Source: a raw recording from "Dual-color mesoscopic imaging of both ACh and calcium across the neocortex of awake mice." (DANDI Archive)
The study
The authors image acetylcholine (ACh) and neuronal calcium together across the dorsal neocortex of awake, head-fixed mice free to run on a wheel, while recording wheel speed, pupil and facial movement. Sessions are spontaneous, with drifting gratings, or with air puffs.

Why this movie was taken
It is one of many recordings collected to relate the two signals to behavioural state; it was not chosen for what it shows. Adult C57BL/6J mouse grabAM05, neonatally injected with AAVs, no stimulus. Left panel: ACh3.0 (extracellular ACh); right: simultaneous jRCaMP1b (neuronal calcium). Both hemispheres, anterior up (may be rotated or mirrored), through intact skull; midline and surroundings masked. Grey is haemodynamically corrected dF/F, brighter is higher: ACh -0.8 to +1.0%, calcium -1.7 to +3.4%. Clip 0 to 59.7 s, 200 frames, about 0.3 s apart, each averaging 3 original frames (10 Hz). Locomotion is scored from 14.9 to 25.5 s, with wheel speed highest at about 21 to 24 s. Median filtering and smoothing limit detail; single cells are not resolved; no added motion or bleaching correction; scale not recorded.

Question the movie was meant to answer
How do ACh and calcium signals vary over space and time across the neocortex, and how, if at all, do they relate to each other and to the animal's behaviour?

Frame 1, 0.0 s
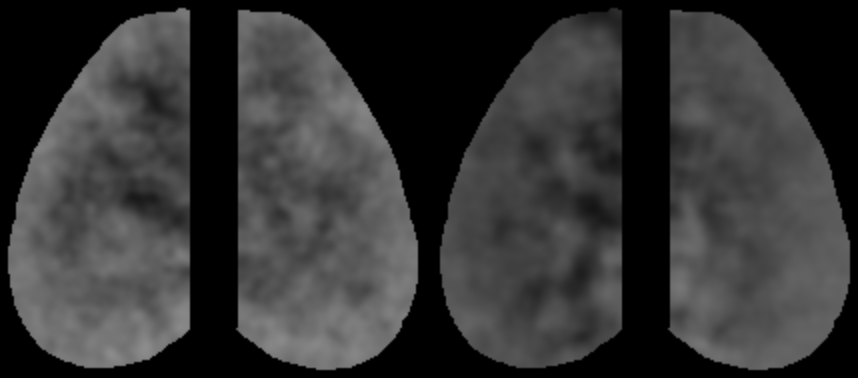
The dorsal neocortex of an awake mouse is being read out through two reporters. ACh3.0, a muscarinic-receptor-based sensor on the cell surface, reports acetylcholine outside cells. In mice, most cortical acetylcholine comes from long-range axons of basal forebrain neurons, which tend to fire more when the animal is aroused or moving. It acts on muscarinic and nicotinic receptors of pyramidal cells and interneurons, shifting cortex from slow, synchronous activity toward a more responsive state. jRCaMP1b reports calcium entering neurons as they fire, pooled here over many somata, dendrites and axons. Because different basal forebrain neurons target different cortical territories, release could be global or regional. The recording can test this, and whether calcium follows the same pattern, as the mouse goes from rest into a run and back.

No locomotion is scored yet, and the cortex looks quiet. Acetylcholine sits below its session baseline, by 0.3 to 0.5% in medial frontal-to-parietal patches and by about 0.2% posteriorly. Neuronal calcium is clearly below baseline too, by about 0.3 to 1%, lowest in medial parietal and posterior cortex and more so in one hemisphere, with no strongly active area. The low patches could be local lulls, but residual vascular signal or noise is possible. One frame cannot show whether the mouse is drowsy or quietly alert.

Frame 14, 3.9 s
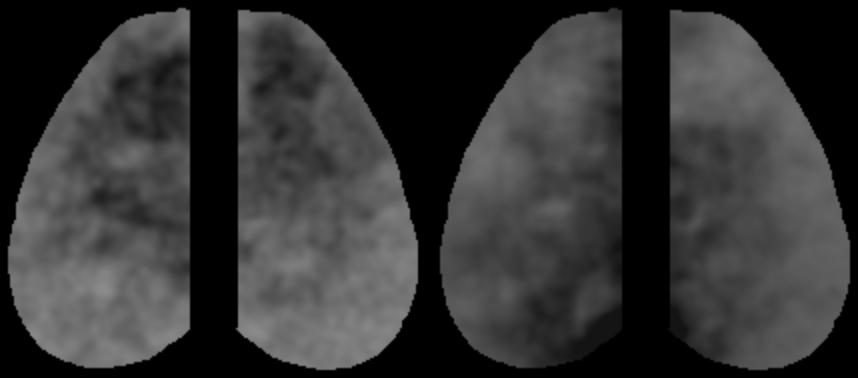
The cortex stays in a low-output resting state, with small fluctuations but no sustained rise in either signal, consistent with no scored locomotion. Extracellular acetylcholine rises slightly around 2.4 to 2.7 s, mostly over parietal and posterior cortex, then falls again. By 3.9 s medial frontal cortex is low in both hemispheres while posterior cortex stays higher. That rough bilateral match suggests regionally uneven cholinergic tone, probably because different basal forebrain neurons supply these territories, although the finer patches change from moment to moment and may be noise.

Neuronal calcium also rises weakly around 2.7 s, highest in frontal cortex of both hemispheres, and fades by 3.6 s. At 3.9 s frontal calcium steps up again by about 0.7% in both hemispheres while frontal acetylcholine has not moved. Callosal or thalamic inputs may co-activate the two sides, and firing here evidently does not need raised acetylcholine. Steps this size are only about three times the usual fluctuation between frames, so one is weak evidence. The flat, sharp-edged calcium low beside the posterior midline is more likely venous-sinus or correction artefact than neuronal silence.

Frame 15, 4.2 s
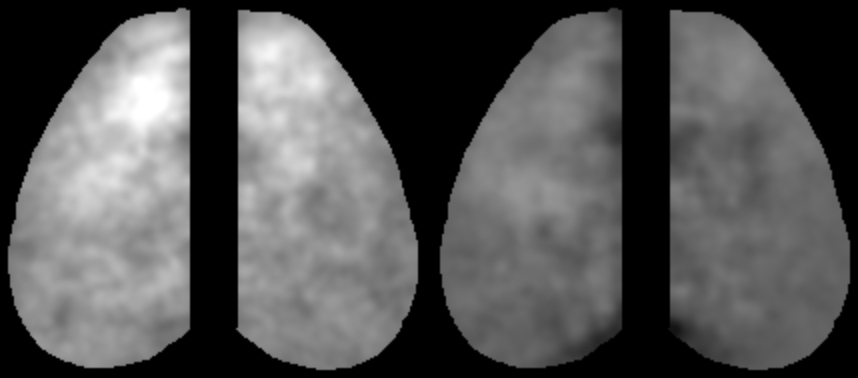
Acetylcholine rises abruptly in frontal cortex, and neuronal calcium rises with it. ACh3.0 goes from its lowest values to among its highest within one 0.3 s step, by about 1.1% in frontal cortex, with the strongest patch in medial frontal cortex of one hemisphere. The other frontal cortex rises almost as much, parietal cortex less (about 0.8%) and posterior cortex least (about 0.3%). The front-to-back difference at 3.9 s has therefore reversed, so it was not a fixed regional tone.

A near-synchronous burst from frontally projecting basal forebrain neurons probably explains this. No running is scored, but small facial movements could be responsible: in other mice, cortical acetylcholine rises sharply after brief facial twitches, more in prefrontal than in sensory cortex (PMC13251989). Motion or imperfect haemodynamic correction remains possible until the rise is seen to persist.

Calcium climbs in the same step by about 1% in parietal and posterior cortex and 0.6% frontally, where it had already begun rising at 3.9 s. It starts from so low a level that it ends only modestly above baseline, and its gain is spread widely instead of peaking frontally. The two signals thus coincide in time but differ in map.

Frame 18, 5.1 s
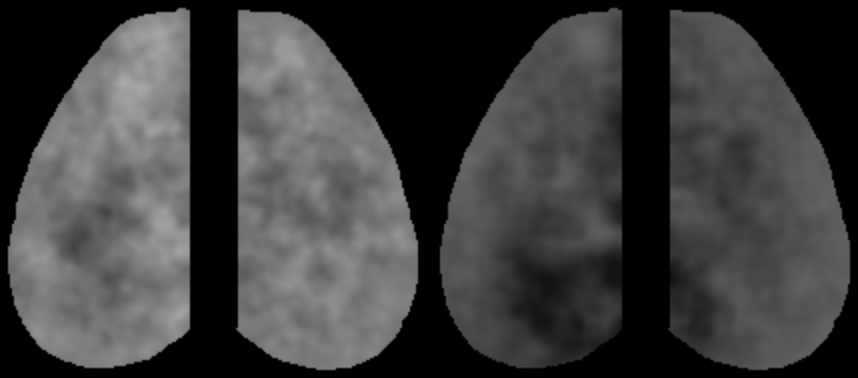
The frontal acetylcholine pulse ends within about a second. ACh3.0 falls from its 4.2 s peak, remains moderately raised in frontal cortex of both hemispheres at 4.5 s and weakly so at 4.8 s, then is near baseline at 5.1 s. This abrupt rise and graded fall suit a brief release cleared by acetylcholinesterase, and make a single-frame motion glitch less likely. With no running scored, cholinergic output can evidently fluctuate regionally at rest.

Neuronal calcium falls over the same second, so the brief co-activation ends in both systems. It drops below baseline across cortex by 4.8 to 5.1 s and most deeply in posterior medial cortex, probably retrosplenial and visual areas, more in one hemisphere than the other. Many neurons there may be pausing together, as in the slow, synchronised states known from quiet mice. The deepest calcium fall lies far from the acetylcholine peak, so a causal link is unsupported. It spreads well beyond the earlier midline artefact, though uncorrected blood-volume change could contribute.

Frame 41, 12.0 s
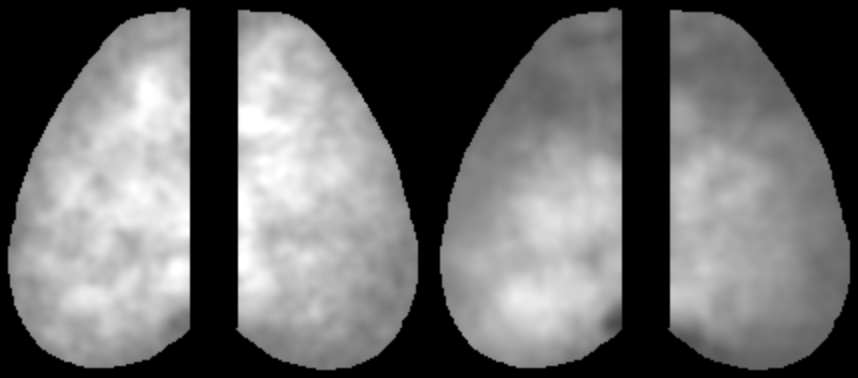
Both systems activate across much of the cortex, about 3 s before running is scored. Before this the resting pattern was broken only once: at 9.3 s acetylcholine rose briefly by about 0.5% over parietal and posterior cortex while frontal cortex stayed low, and calcium rose with it by 0.6 to 0.8% but remained below baseline. Calcium then fell again over medial parietal and posterior cortex by 10.8 s, while staying higher frontally.

The larger event builds over three steps. From 11.4 s ACh3.0 climbs in parietal and posterior cortex, and by 11.7 s it has covered much of its rise while calcium has only regained baseline. By 12.0 s acetylcholine is high in both hemispheres, with frontal cortex joining last, so release is far broader than the 4.2 s frontal pulse. Calcium leaps by almost 2% in the parietal and posterior areas that had just been low, more in one hemisphere, and least frontally. An arousal, perhaps with whisking or postural movement, probably recruits basal forebrain neurons and also drives cortex through thalamic and other neuromodulatory inputs. The differing maps argue against one shared optical artefact, though motion or residual blood signal could contribute. Acetylcholine is ahead by about one frame, but jRCaMP1b reports firing slowly, so which system leads is unresolved.

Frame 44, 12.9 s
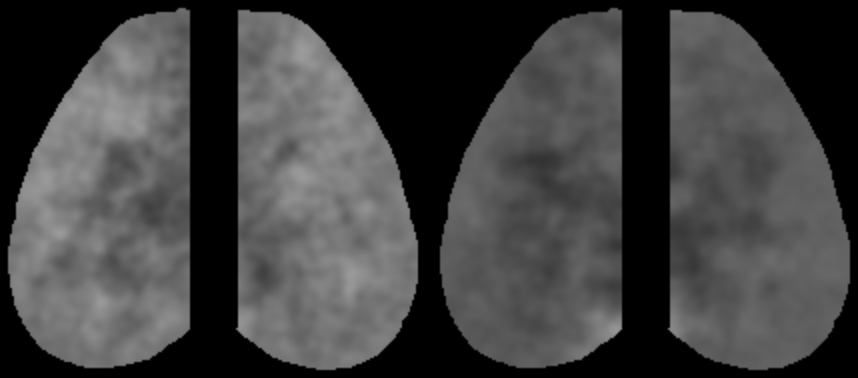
The activation at 12.0 s ends within a second, so it was a transient arousal-like event. Neuronal calcium falls first: parietal and posterior areas are still active at 12.3 s but near baseline by 12.6 s, so the synchronous firing had probably largely stopped. Acetylcholine outlasts it, still broadly raised at 12.6 s before dropping to around or below baseline by 12.9 s. Continued release, clearance by acetylcholinesterase and different sensor off-rates could all produce this lag, so it does not establish that one signal drives the other.

At 12.9 s both reporters dip in medial parietal cortex. Neurons there may be pausing after their shared activation while cholinergic input lapses. However, calcium fell by more than half of its excess in about 0.3 s, faster than the half-decay of about 0.5 s measured for jRCaMP1b in mouse visual cortex (PMC4846379), so incompletely corrected blood volume or motion probably sharpens the fall. The calcium low beside the posterior midline turns high relative to neighbouring cortex as that cortex falls, supporting its vascular or correction origin. Running is still not scored.

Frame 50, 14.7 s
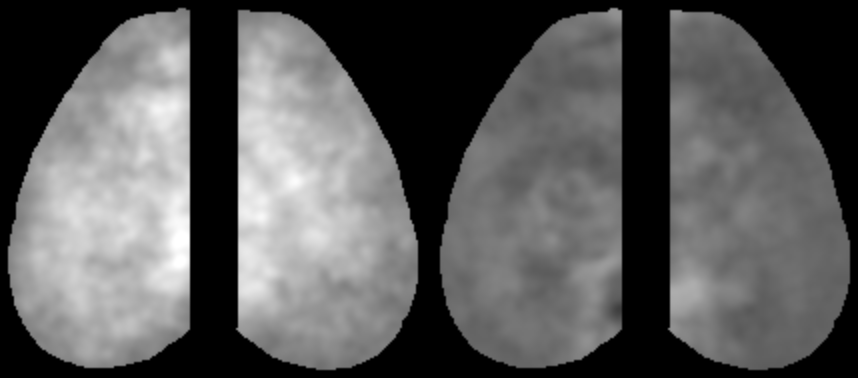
Acetylcholine and neuronal calcium both rise across the two hemispheres just before the mouse is scored as running at 14.9 s. Both systems first sink into a deeper lull. ACh3.0 reaches its low at about 13.5 s in medial frontal and parietal cortex, while calcium falls most in posterior cortex of one hemisphere through 13.8 s. These different maps and timings mean that one shared blood-volume or motion change is unlikely to explain the whole lull. Neurons there are probably pausing together as cholinergic input lapses.

Acetylcholine recovers partly by 13.8 s, then jumps by about 0.6% in parietal cortex at 14.4 s and climbs further at 14.7 s, strongest along the midline. In other mice, activity of cholinergic axons rises in the second before walking, along with whisker movement (PMC10238096), so broad basal forebrain recruitment during such preparatory movements could explain this lead. Calcium leaves its trough in the same 14.4 s step and by 14.7 s has gained about 1.2 to 1.4%, to modestly above baseline and highest in posterior medial cortex. The two systems therefore leave the lull together, perhaps through a shared arousal drive, although the calcium gain is only about half of that at 12.0 s.

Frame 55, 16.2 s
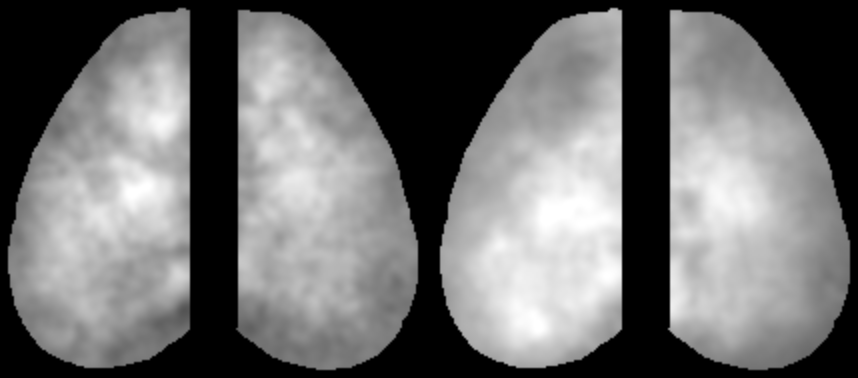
Neuronal calcium surges across parietal and posterior cortex about 1 s after running is scored. It had already climbed to about 0.6% above baseline by 15.0 s together with the pre-run acetylcholine rise, then stayed modestly raised there through 15.6 s while frontal cortex hovered around baseline. Calcium then rises broadly at 15.9 s and reaches nearly 3% in parietal cortex by 16.2 s, more in posterior cortex of one hemisphere and least in lateral frontal cortex. This resembles the 12.0 s map, so the same networks probably respond to movement or arousal, through thalamic, visual and body-sensory input. Uneven sensor expression could exaggerate the hemispheric difference.

Extracellular acetylcholine comes in two pulses around run onset. The pre-run rise persists to 15.0 s and fades by 15.6 s as running continues. It returns at 15.9 s in medial frontal and parietal patches, and by 16.2 s matches the first pulse in parietal cortex but not yet frontally. Both pulses come with rising calcium, but the second, of similar size so far, meets a calcium response more than four times as high. Acetylcholine alone therefore does not set pooled firing, and jRCaMP1b's slower response could delay the calcium signal somewhat.

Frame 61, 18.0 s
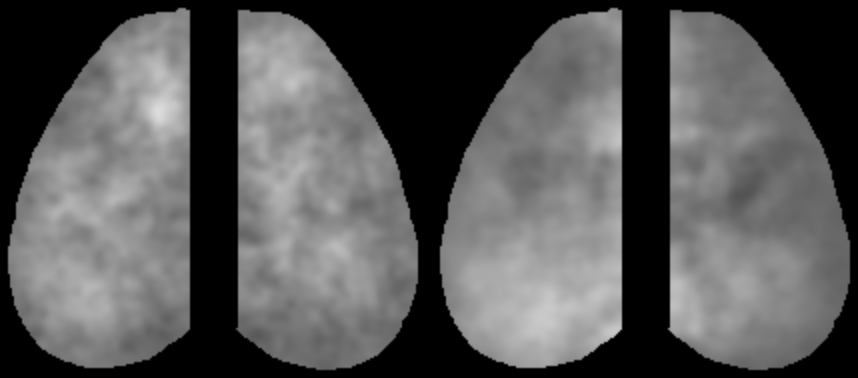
Acetylcholine release and cortical firing peak together early in the run, then fade while the mouse is still scored as running. By 16.5 s ACh3.0 approaches or exceeds 1% across much of medial and parietal cortex in both hemispheres, so this pulse outgrows the pre-run rise. Calcium peaks at about 3% in parietal and posterior cortex, highest in one hemisphere, again sparing frontal cortex. Both dip at 16.8 s, rebound at 17.1 s and drop by 17.4 s, consistent with a shared, fluctuating arousal or movement drive. A narrow low beside the midline at 17.4 s appears in both reporters, so vessels or motion probably add to this shared signal.

By 18.0 s acetylcholine is close to baseline except for a medial frontal patch. Calcium has fallen to about 0.5% in parietal cortex, still well above its resting level before the run, and stays higher posteriorly at 1.1 to 1.7%. Visual or retrosplenial input probably sustains firing there. With wheel speed not peaking until about 21 s, neither signal simply tracks speed.

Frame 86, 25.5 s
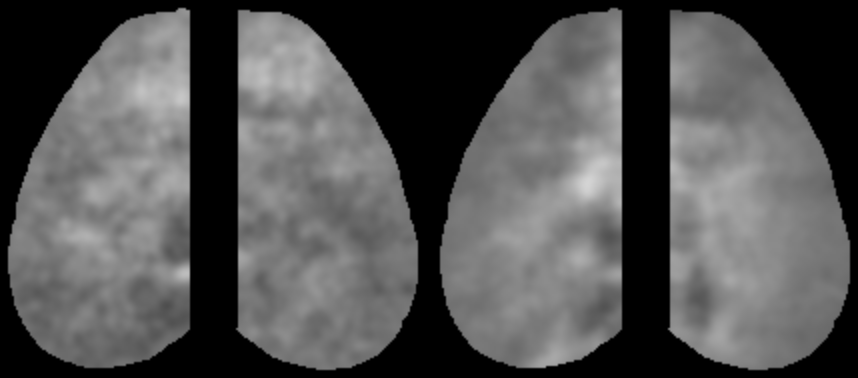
The two systems settle into different territories during the run. Acetylcholine stays modestly raised in medial frontal cortex of both hemispheres through 25.5 s, and in parietal cortex until about 24 s, while posterior cortex returns to around or below baseline. Frontally projecting basal forebrain neurons are probably maintaining this release, a steadier pattern than the pulses at run onset.

Neuronal calcium remains high throughout, in repeated surges. It climbs back to over 2% by 18.9 s while acetylcholine sits at its lowest of the run so far, and at 20.1 to 20.4 s a sharply bounded posterior region of one hemisphere, probably visual cortex, reaches nearly 3%. Running can boost visual responses in mice, so locomotor drive or visual input may contribute. ACh3.0 is low beside the posterior midline just then, so high local acetylcholine does not accompany this firing, though imperfect blood-volume correction could exaggerate the opposition.

During the fastest running parietal calcium holds at about 1.4% on average, as it did while the mouse moved more slowly, and posterior calcium declines, so neither region's signal simply follows speed. Calcium sinks at 24.6 to 24.9 s as the wheel slows, bursts to about 2% in parietal and posterior cortex at 25.2 s, with little acetylcholine, and is halving at 25.5 s as running ends. The paired posterior midline lows may be partly vascular.

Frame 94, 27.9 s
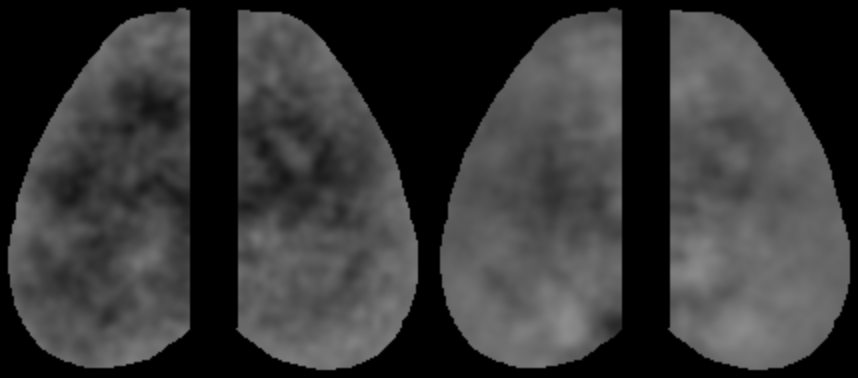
Frontal acetylcholine release outlasts the run by nearly 2 s, then lapses. ACh3.0 stays raised in frontal cortex of both hemispheres through 27.3 s, longer than the 4.2 s pulse took to clear, so frontally projecting basal forebrain neurons are probably still releasing it during lingering arousal or small movements. The pupil, still near its largest size in this record, fits lingering arousal. Acetylcholine fades by 27.6 s and drops below baseline from frontal to parietal cortex at 27.9 s, perhaps as these neurons pause together. That last step is abrupt, so motion or residual blood signal needs excluding by persistence.

Calcium splits by region. In parietal cortex it falls from over 1% to around baseline by 25.8 to 26.1 s, and in posterior cortex of one hemisphere, probably visual, to about 1% below baseline by 26.7 s, possibly from lost locomotor drive or a spontaneous pause. Medial frontal calcium instead stays raised, up to about 0.9% at 27.0 to 27.3 s in both hemispheres, and fades together with the frontal acetylcholine. Posterior firing rebounds at 27.6 s just as both frontal signals wane. Frontal cortex thus keeps its two signals in step while posterior cortex follows its own course.

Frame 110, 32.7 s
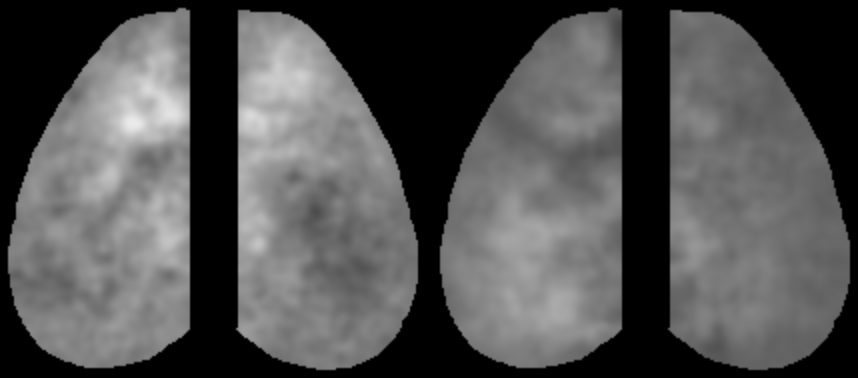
With the run over, the cortex sinks into a lull lasting about 4 s before acetylcholine abruptly returns. The acetylcholine drop at 27.9 s persists, so it was not a motion glitch. ACh3.0 reaches its lowest levels of the lull in medial frontal and parietal patches of both hemispheres at 31.2 s, probably because basal forebrain neurons supplying them become less active as arousal falls. The pupil shrinks over this period, which supports falling arousal. Slow post-run blood-volume change could deepen both lows, and a spot beside the midline at 28.8 s, high in both reporters, is probably a shared optical artefact.

Neuronal calcium bottoms earlier, around 29.4 to 30.6 s, mainly in parietal and posterior cortex and more in one hemisphere. Frontal firing briefly recovers at 31.2 s while acetylcholine is lowest, so the two lulls are not locked together.

Between 31.8 and 32.7 s, ACh3.0 swings by about 0.9% to high in frontal cortex of both hemispheres. Calcium rises through the same second by more than 1% in parietal and posterior cortex of both hemispheres, and by almost 2% posteriorly in one. Without scored running, a brief arousal or small movement probably drives both, again with different maps.

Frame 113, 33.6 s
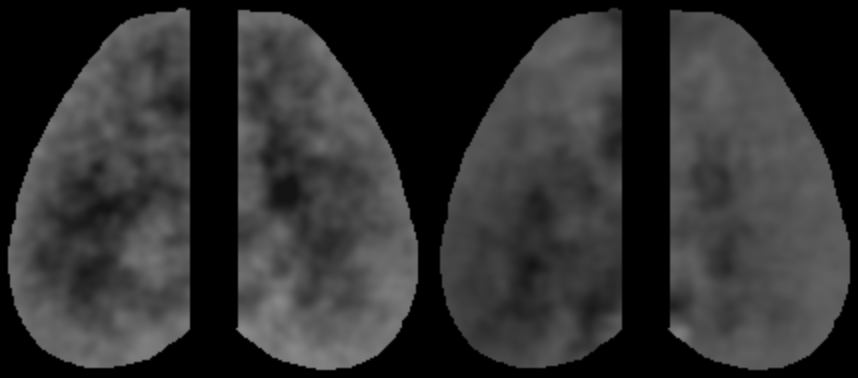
The frontal acetylcholine pulse ends within about a second, and both systems fall back into a lull, so this was another transient event and not a return to sustained release. ACh3.0 fades to near baseline in frontal cortex at 33.0 s and slips just below it by 33.3 s, a graded decline that suits release stopping while acetylcholinesterase clears what remains. It then drops further at 33.6 s across frontal and parietal cortex of both hemispheres, while posterior and lateral margins stay nearer baseline.

Neuronal calcium holds posteriorly until 33.0 s, then falls by about 1.2% in one step in one hemisphere, below baseline by 33.3 s, and deepens at 33.6 s in parietal and posterior cortex, more in that hemisphere. Neurons there are probably pausing together as the brief arousal lapses, much as at 12.9 s. However, the lows now partly overlap in parietal cortex, and a round medial parietal spot appears low in both reporters. Delayed blood flow after activation, incompletely corrected, could therefore deepen both dips.

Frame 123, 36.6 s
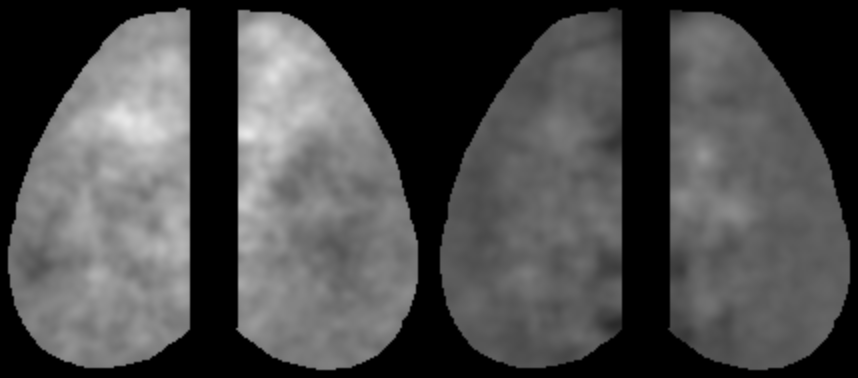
Frontal acetylcholine returns in another abrupt pulse without scored running, about 4 s after the last, and this time pooled cortical firing rises with it only moderately. The lull first deepens: ACh3.0 is lowest in parietal patches of both hemispheres at about 34.2 s and partly recovers by 35.1 s. Frontal cortex stays low until 36.0 s, while posterior and some parietal cortex already edges up. By 36.6 s acetylcholine is high across frontal cortex of both hemispheres and moderately raised behind it, probably because frontally projecting basal forebrain neurons fire together during a brief arousal or small movement.

Neuronal calcium is low, about 0.5 to 1% below baseline in parietal and posterior cortex at 36.0 s. It climbs by 0.6 to 0.9% in parietal cortex over the same two steps, ending around baseline with weak medial parietal spots above it in one hemisphere, while frontal calcium stays near baseline. As at 4.2 s, calcium gains broadly from a low level but does not follow the frontal peak of acetylcholine. During the deepest acetylcholine low, the calcium map differs, which weakens shared blood flow as the whole explanation for both dips, though the fixed parietal spot may still be vascular.

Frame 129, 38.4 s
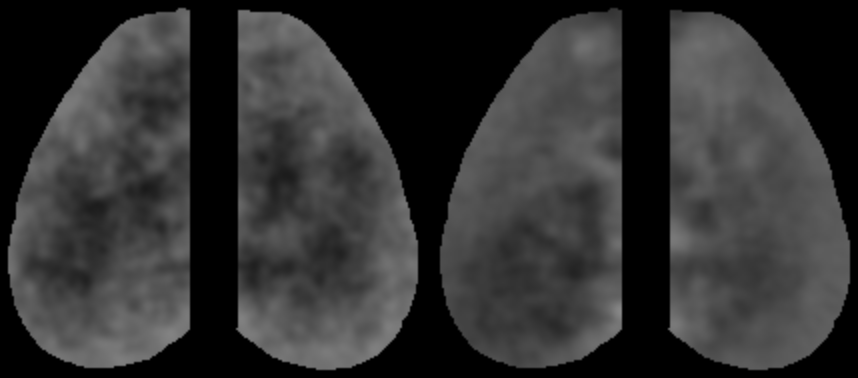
The acetylcholine pulse spreads beyond frontal cortex, then gives way to a lull shared by both systems. ACh3.0 holds its frontal peak in both hemispheres at 36.9 to 37.2 s, and by 37.2 s it is raised along medial cortex as far as posterior areas. Basal forebrain neurons supplying posterior territories were probably recruited slightly later, as slow diffusion between regions could not cover this distance. The signal stays moderately raised through 37.8 s, so release probably continued longer than in the pulse near 32.7 s.

Neuronal calcium keeps rising weakly, to about 0.6% in posterior cortex of one hemisphere at 37.2 s and 0.3 to 0.4% in parietal cortex of both at 37.8 s, so its response outlasts the acetylcholine peak.

At 38.1 s both signals fall together, deepening by 38.4 s. Acetylcholine drops below baseline from frontal to parietal cortex, and calcium falls in parietal and posterior cortex of both hemispheres, somewhat more in one. Falling arousal probably withdraws both drives, though overlapping lows could include delayed blood-volume change. The posterior midline calcium patch again turns relatively high as neighbouring cortex falls, supporting its artefactual origin.

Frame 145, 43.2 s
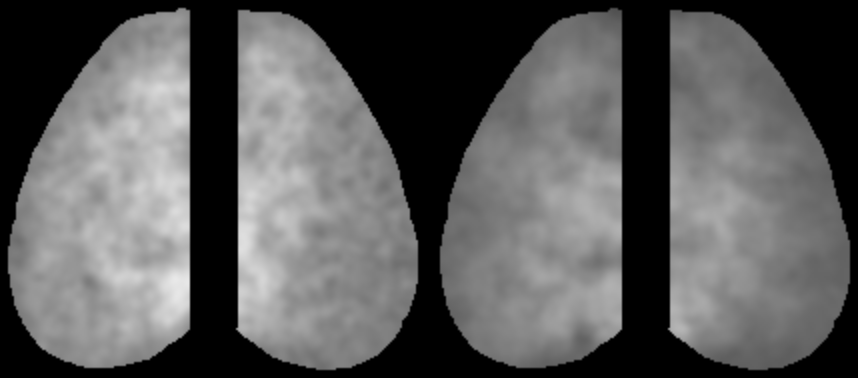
After about 4 s of lull, both systems reactivate across much of the cortex without scored running, posterior acetylcholine and calcium together and frontal acetylcholine last. ACh3.0 recovers slowly from 39.3 s, posterior cortex sooner than frontal, so cholinergic tone probably returns unevenly. Calcium climbs part of the way to baseline by 39.9 s, then at 41.1 s drops sharply in posterior medial cortex of both hemispheres, more in one, and stays low until 42.0 s. Retrosplenial and visual neurons there may be pausing together. ACh3.0 falls only slightly there and shows no matching patch, which argues against shared motion, though vessels beside the midline could contribute.

At 42.3 s posterior calcium rebounds by up to 1.3% in one step and acetylcholine rises with it by 0.3 to 0.4% in posterior and parietal cortex. Frontal calcium is slightly above baseline while frontal acetylcholine is still low, so this frontal firing did not need raised acetylcholine. By 43.2 s acetylcholine is high medially from frontal to posterior cortex, and calcium has jumped to about 1% in parietal and posterior areas. A brief arousal probably recruits both systems from the back of the cortex first and frontal cholinergic output within the next second. The map resembles 12.0 s, with a calcium response about half as high.

